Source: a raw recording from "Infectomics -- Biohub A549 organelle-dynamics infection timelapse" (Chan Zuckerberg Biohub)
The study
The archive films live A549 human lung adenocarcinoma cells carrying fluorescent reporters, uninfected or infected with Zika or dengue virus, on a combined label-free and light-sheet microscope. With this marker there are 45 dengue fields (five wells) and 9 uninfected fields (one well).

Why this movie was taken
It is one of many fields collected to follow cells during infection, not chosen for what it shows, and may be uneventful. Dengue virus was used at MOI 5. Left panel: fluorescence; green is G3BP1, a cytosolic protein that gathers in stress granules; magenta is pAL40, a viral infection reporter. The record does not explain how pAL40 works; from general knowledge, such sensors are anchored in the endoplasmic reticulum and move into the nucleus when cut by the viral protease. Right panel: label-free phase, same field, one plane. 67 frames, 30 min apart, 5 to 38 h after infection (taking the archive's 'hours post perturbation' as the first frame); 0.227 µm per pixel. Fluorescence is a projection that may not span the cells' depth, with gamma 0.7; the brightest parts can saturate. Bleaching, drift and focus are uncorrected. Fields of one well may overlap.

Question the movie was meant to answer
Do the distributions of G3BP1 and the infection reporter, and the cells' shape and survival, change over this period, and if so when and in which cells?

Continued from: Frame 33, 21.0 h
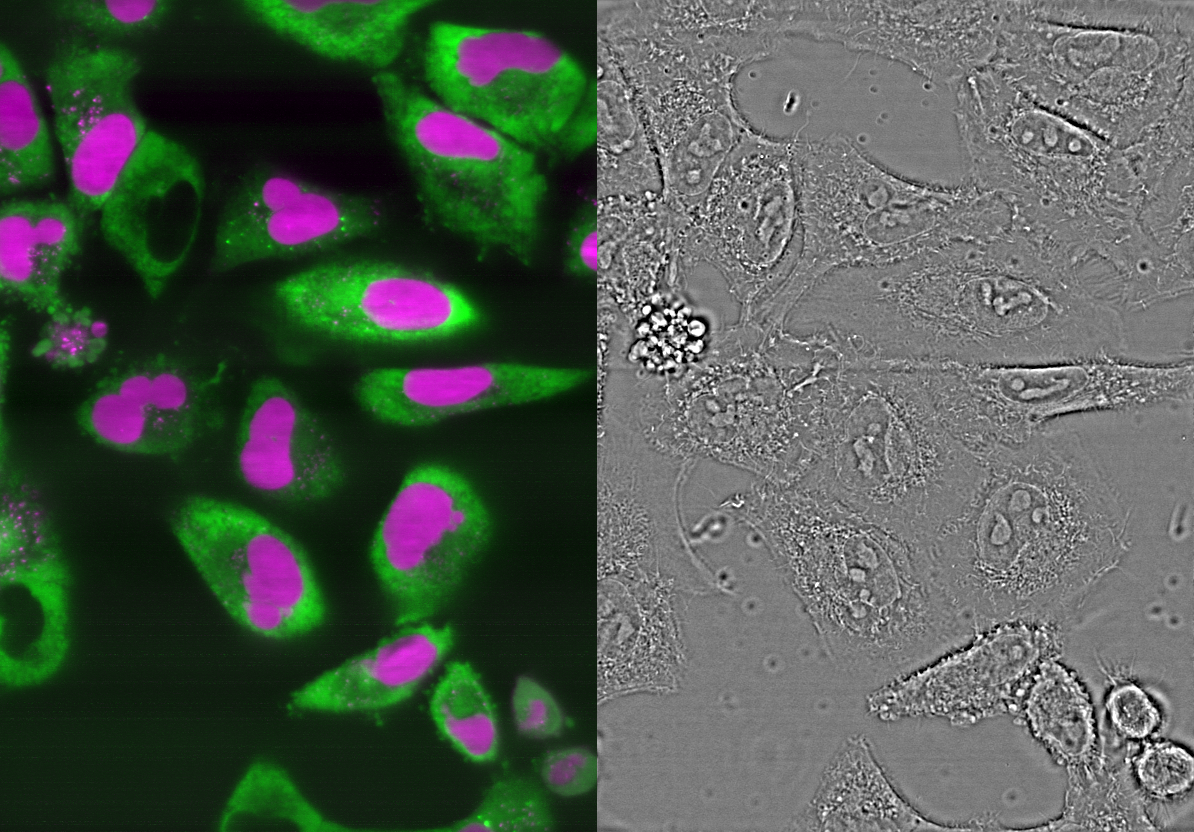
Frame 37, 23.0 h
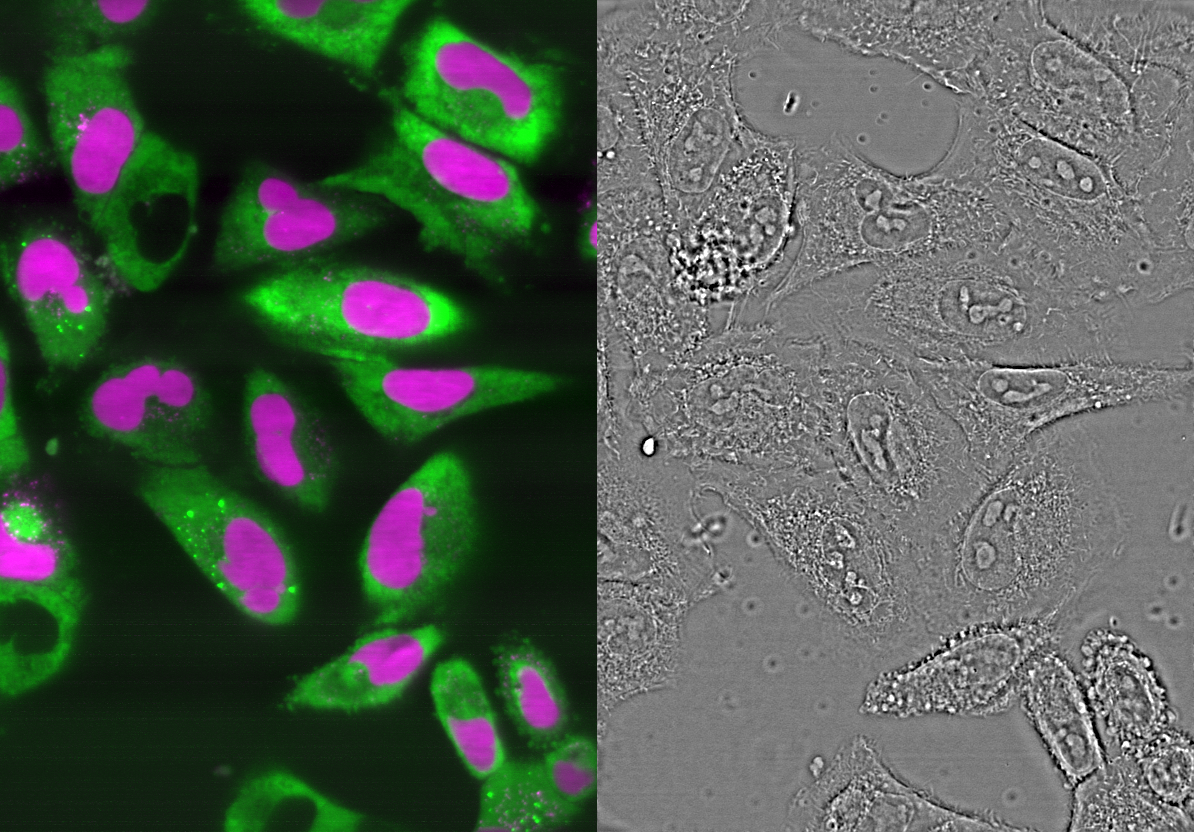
G3BP1 is now reorganising in nucleus-positive cells one at a time, in two patterns. In the large central cell it is diffuse through 22.0 h, forms a few puncta at 22.5 h, then many by 23.0 h as the diffuse pool dims. The lobed cell beside the corpse gains puncta at 23.0 h, while those in the first granule-forming cell fade by 22.5–23.0 h. These fit brief, unsynchronised translational stress. In a left-edge cell with a pAL40-rich nucleus, G3BP1 instead gathers from 22.0 h into a single dense body in the nuclear concavity, ringed by pAL40 puncta, too large and too fixed for ordinary granules; it may be the centrosomal or ER-rich region where dengue replicates, but nothing here marks it. Uninfected fields show neither pattern. PKR sensing of viral double-stranded RNA is one possible granule trigger, though in Huh7 liver cells dengue induced only a few sporadic, oscillating granules or none detectable [PMC5225315], so suppression here looks incomplete.

The apoptotic corpse loosens, loses most of its fluorescence and ends up against the reporter-poor cell; leakage from its fragments is likely, and engulfment possible but unproven. That neighbour stays attached, its nucleus dark. Of the newest daughters, one spreads by 21.5 h and concentrates pAL40 in its nucleus; its sister stays rounder. Most other nuclei hold their plateau.

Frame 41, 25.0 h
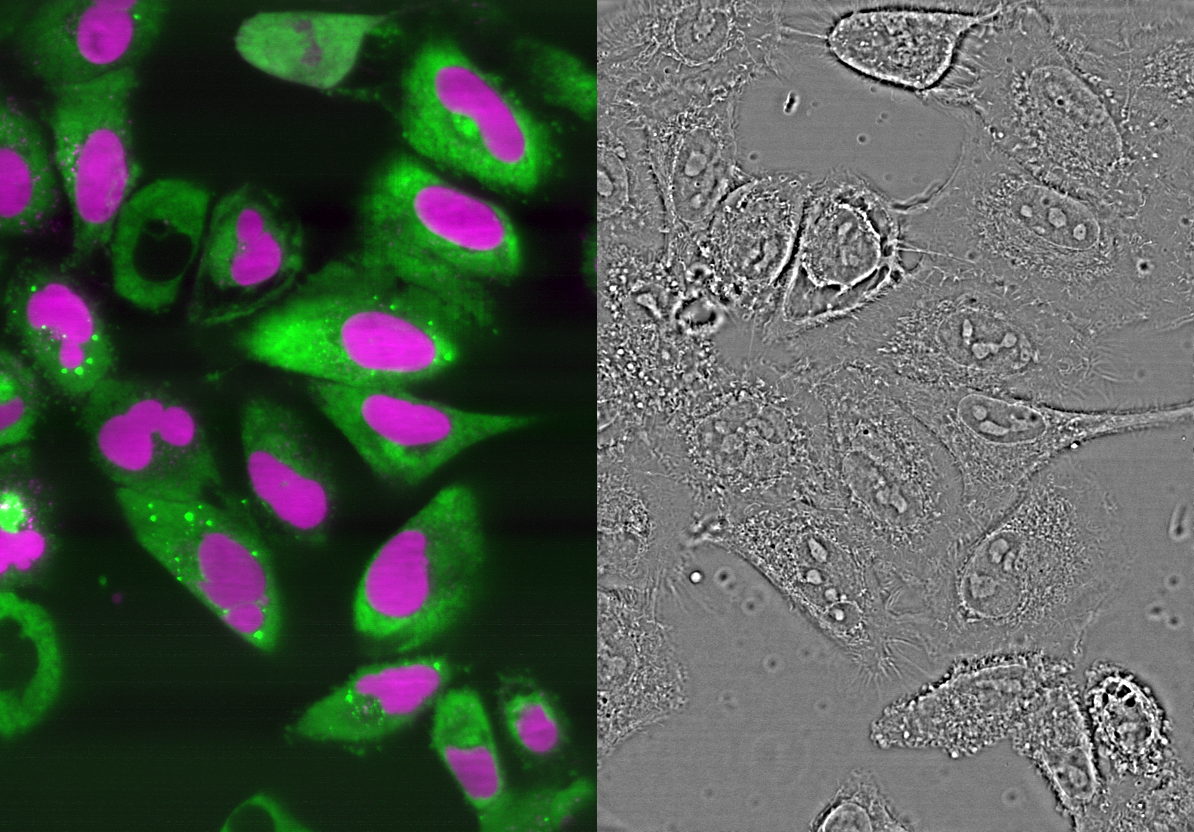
Granule formation is spreading cell by cell among nucleus-positive cells, with different lifetimes, as expected if each cell sets its own translational stress. In the large central cell and the lobed cell near the corpse, G3BP1 puncta persist throughout, changing position and size. The upper-right cell has many at 24.0 h and few by 24.5 h, so assembly can reverse within about 30 min. The upper spindle cell of the lower-right group gains puncta from 24.0 h, and the bright central spindle cell shows them at 25.0 h. PKR remains plausible but untested; the reporter-poor cell still has a dark nucleus and no clear granules.

At the top edge, a multilobed, nucleus-positive cell rounds up between 24.5 and 25.0 h. Its pAL40 spreads through the cell around an irregular G3BP1-poor patch, probably chromosomes after envelope breakdown, although rupture in a dying cell is possible.

The first granule-former contracts against the reporter-poor cell, its edge ruffling and its nucleus narrowing. A small lower-right cell rounds and looks vacuolated. Whether either is dying is undecided.

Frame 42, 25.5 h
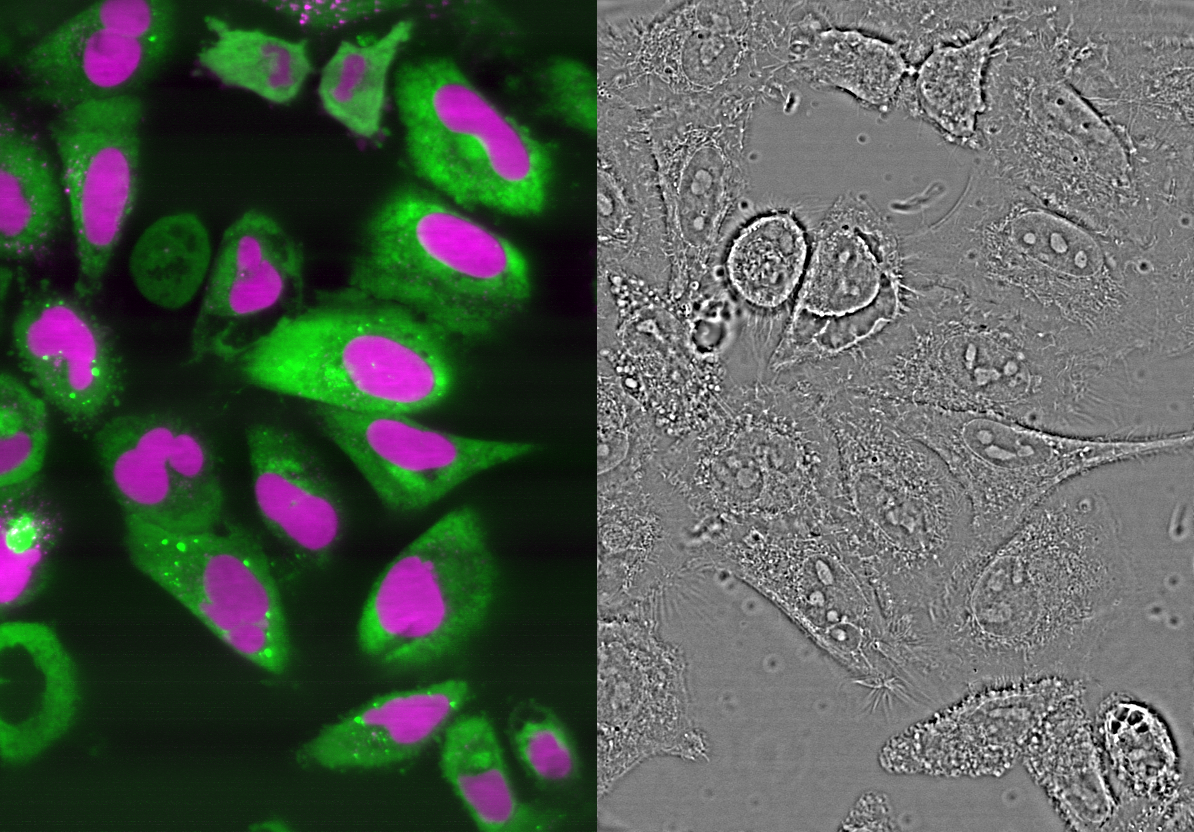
Two cells are in division, so the mitotic machinery still works 25 h into exposure. The top-edge cell has split into two angular daughters joined by a narrow bridge, probably the midbody, and pAL40 is already concentrating in a small, still-faint nucleus in each. This settles my earlier doubt: its dispersed pAL40 came from envelope breakdown in mitosis, not fatal rupture.

The reporter-poor cell now rounds up, and G3BP1 floods the space its nucleus had excluded, leaving only irregular dark patches. Those are probably condensed chromosomes, so this looks like prometaphase; its smooth outline and retained G3BP1 make lysis less likely. Its low pAL40 still leaves its infection status unknown.

G3BP1 granules persist in the lobed cell near the corpse and the upper lower-right spindle cell, but look fewer in the large central cell and remain sparse in the bright spindle cell. Assembly therefore stays independent in each cell. The vacuolated lower-right cell stays rounded but keeps pAL40 in its nucleus, so it has not yet broken down.

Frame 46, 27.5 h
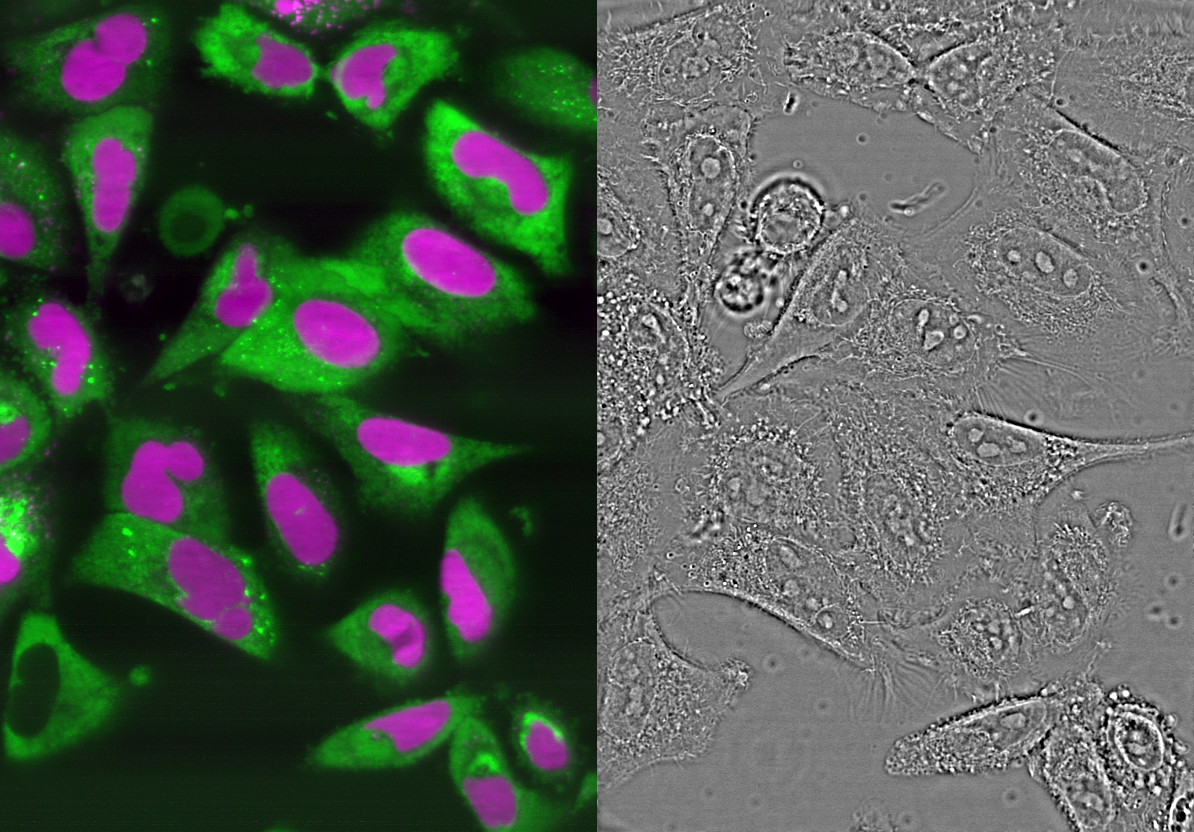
Division now runs to completion in one infected-looking cell and apparently stalls in another. The large nucleus-positive cell at lower right rounds and disperses pAL40 at 26.5 h, is two cells by 27.0 h, and both daughters hold bright nuclei by 27.5 h. The top-edge daughters likewise respread with refilled nuclei.

The reporter-poor cell never cleaves. It stays round for 2 h. Its dark patches line up into a bar resembling a metaphase plate by 26.5 h, beside a separate round G3BP1-excluding body; by 27.0 h only the round body shows, and the cell shrinks and dims. It may have left mitosis without dividing or be dying after mitotic arrest, and the round body could be a vacuole or a nucleus; its infection status remains unknown.

G3BP1 keeps changing form. Puncta fade from the upper lower-right spindle cell by 26.5 h and persist in the large central cell. In the bright spindle cell a dense patch sits against the nucleus from 26.0 to 27.0 h, then is replaced by fine puncta at 27.5 h, when puncta also appear in the first granule-former and cells near the edges; such simultaneous appearance could partly reflect focus. The long-tailed central cell and the two small lower-right cells also concentrate G3BP1 beside their nuclei, the former steadily since 25.5 h, so juxtanuclear accumulation is now common. The first granule-former and the vacuolated cell both respread, so neither was dying irreversibly.

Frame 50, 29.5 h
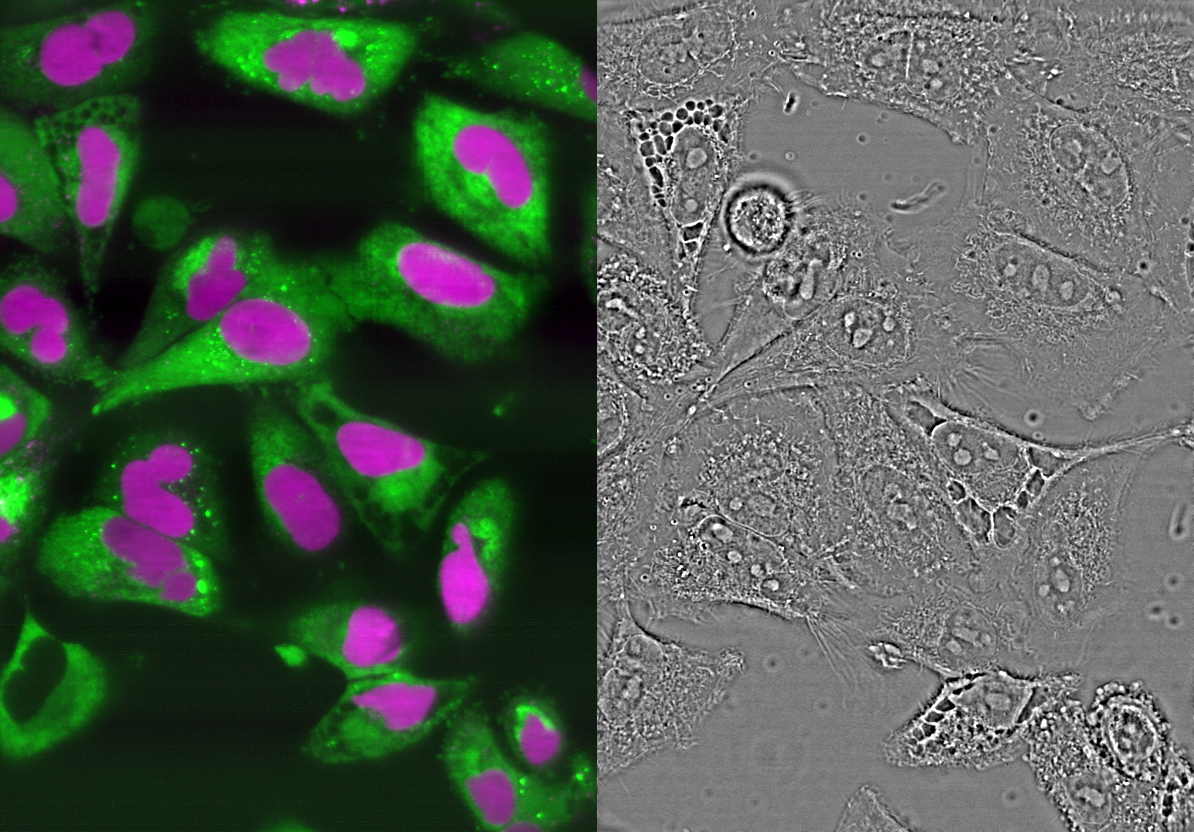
Large vacuoles now swell in three cells with high nuclear pAL40, probably by dilation of ER or endosomal/macropinocytic compartments. The long-tailed central cell shows the first at 28.0 h, around the dense G3BP1 body already sitting against its nucleus. The narrow upper-left cell fills along its margins by 28.5–29.0 h, and a lower-right spindle cell follows at 29.0 h. The vacuoles exclude G3BP1 and spare the nuclei. Zika can cause ER-derived vacuolation and paraptosis-like death in other cells [PMC6971992], but these cells remain attached and no membrane marker identifies the source.

The top-edge daughters come together by 28.0 h into one continuous G3BP1 outline enclosing adjoining nuclei. Cytokinesis may have regressed, leaving a binucleate cell, but a phase boundary between the nuclei means close apposition remains possible.

In the rounded reporter-poor cell, irregular chromosome-like patches are visible again at 28.0 h beside the round body, then both lose contrast as the cell shrinks and dims, favouring death over nuclear re-formation. G3BP1 granules appear in the central lobed cell from 28.5 h as its diffuse pool dims, while those in its lower neighbour gather into larger bodies, consistent with condensate fusion. Nuclear pAL40 is somewhat lower in most cells than at 27.0 h; the drop is nearly synchronous, so focus may contribute.

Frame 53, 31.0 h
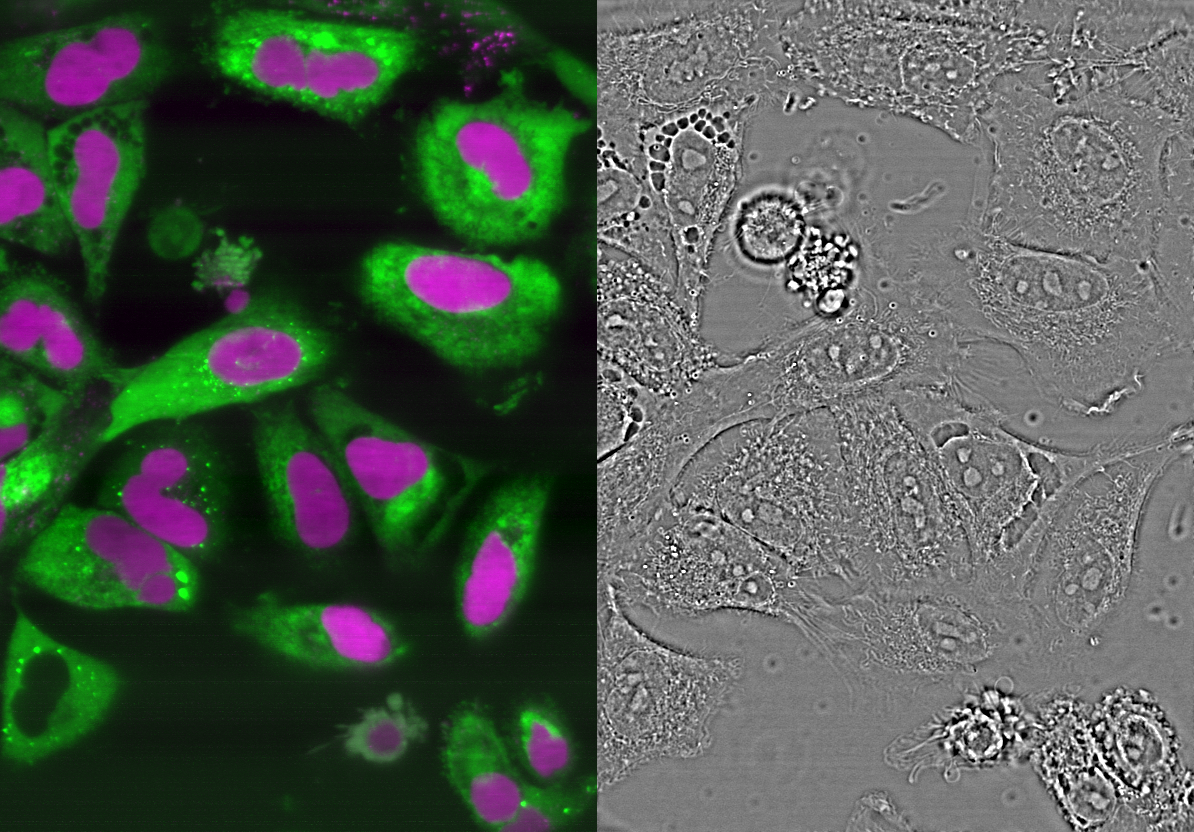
Two nucleus-positive cells now die, so cell loss is accelerating late in exposure. The vacuolated lower-right spindle cell collapses into blebs by 30.0 h, about an hour after its vacuoles appeared; the first granule-former does so by 30.5 h, without large vacuoles, its nucleus breaking up by 31.0 h. Both then hold little G3BP1, probably through leakage. Apoptosis or another lytic end fits, and dengue is a plausible cause. Vacuolation is not promptly fatal, though: the long-tailed cell's vacuoles partly shrink, and the narrow upper-left cell stays attached with its own.

G3BP1 granules newly appear at 31.0 h in the lower-left cell whose nucleus lacks pAL40. It carries too little reporter to be called uninfected, but granules are no longer confined to nucleus-positive cells. Elsewhere puncta persist around the bright spindle cell's nucleus and as large bodies in the lobed cell's lower neighbour.

The boundary between the top-edge nuclei is no longer evident, strengthening the case for a binucleate cell.

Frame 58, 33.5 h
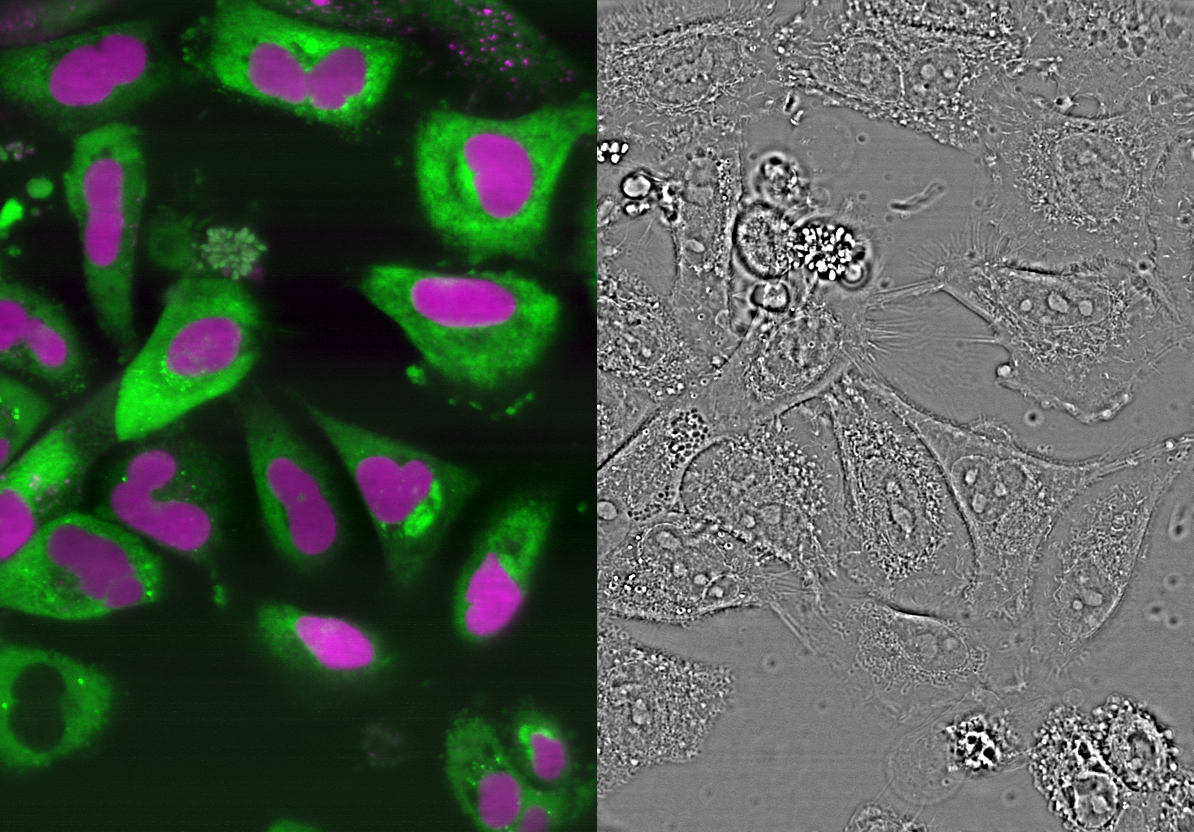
Several cells now resolve their granules and vacuoles while others are lost, so neither sign commits a cell to death. G3BP1 puncta fade in the bright spindle cell from about 32.5 h and become sparse in the central lobed cell and the pAL40-poor lower-left cell by 33.5 h. The lobed cell's lower neighbour merges, separates and then loses much of its large bodies. Relief of translational stress is plausible, though focus could hide small granules. The formerly long-tailed central cell does the opposite: as its vacuoles clear by about 32.0 h, G3BP1 packs into a compact body pressed against its nucleus, several times brighter than the surrounding cytoplasm. TIA-1, a stress-granule protein, is recruited to perinuclear replication sites in tick-borne encephalitis infection [PMC6613768]; something similar is a guess here.

The narrow upper-left cell's large vacuoles shrink away while it stays attached, as the central cell's did, probably through fluid loss or fusion with the plasma membrane. Small vacuoles now crowd a left-side cell.

The lower-right dying cell balloons at 32.5 h and loses nearly all G3BP1 and pAL40 by 33.0 h, indicating membrane rupture, perhaps secondary necrosis. A nucleus-positive left-edge cell withdraws by 33.0 h; blebbed, G3BP1-bright fragments appear there at 33.5 h, probably its remains. In surviving cells nuclear pAL40 no longer holds its plateau: it is roughly 15-40% below its 26 h level, through reporter loss, reduced supply, bleaching or focus.

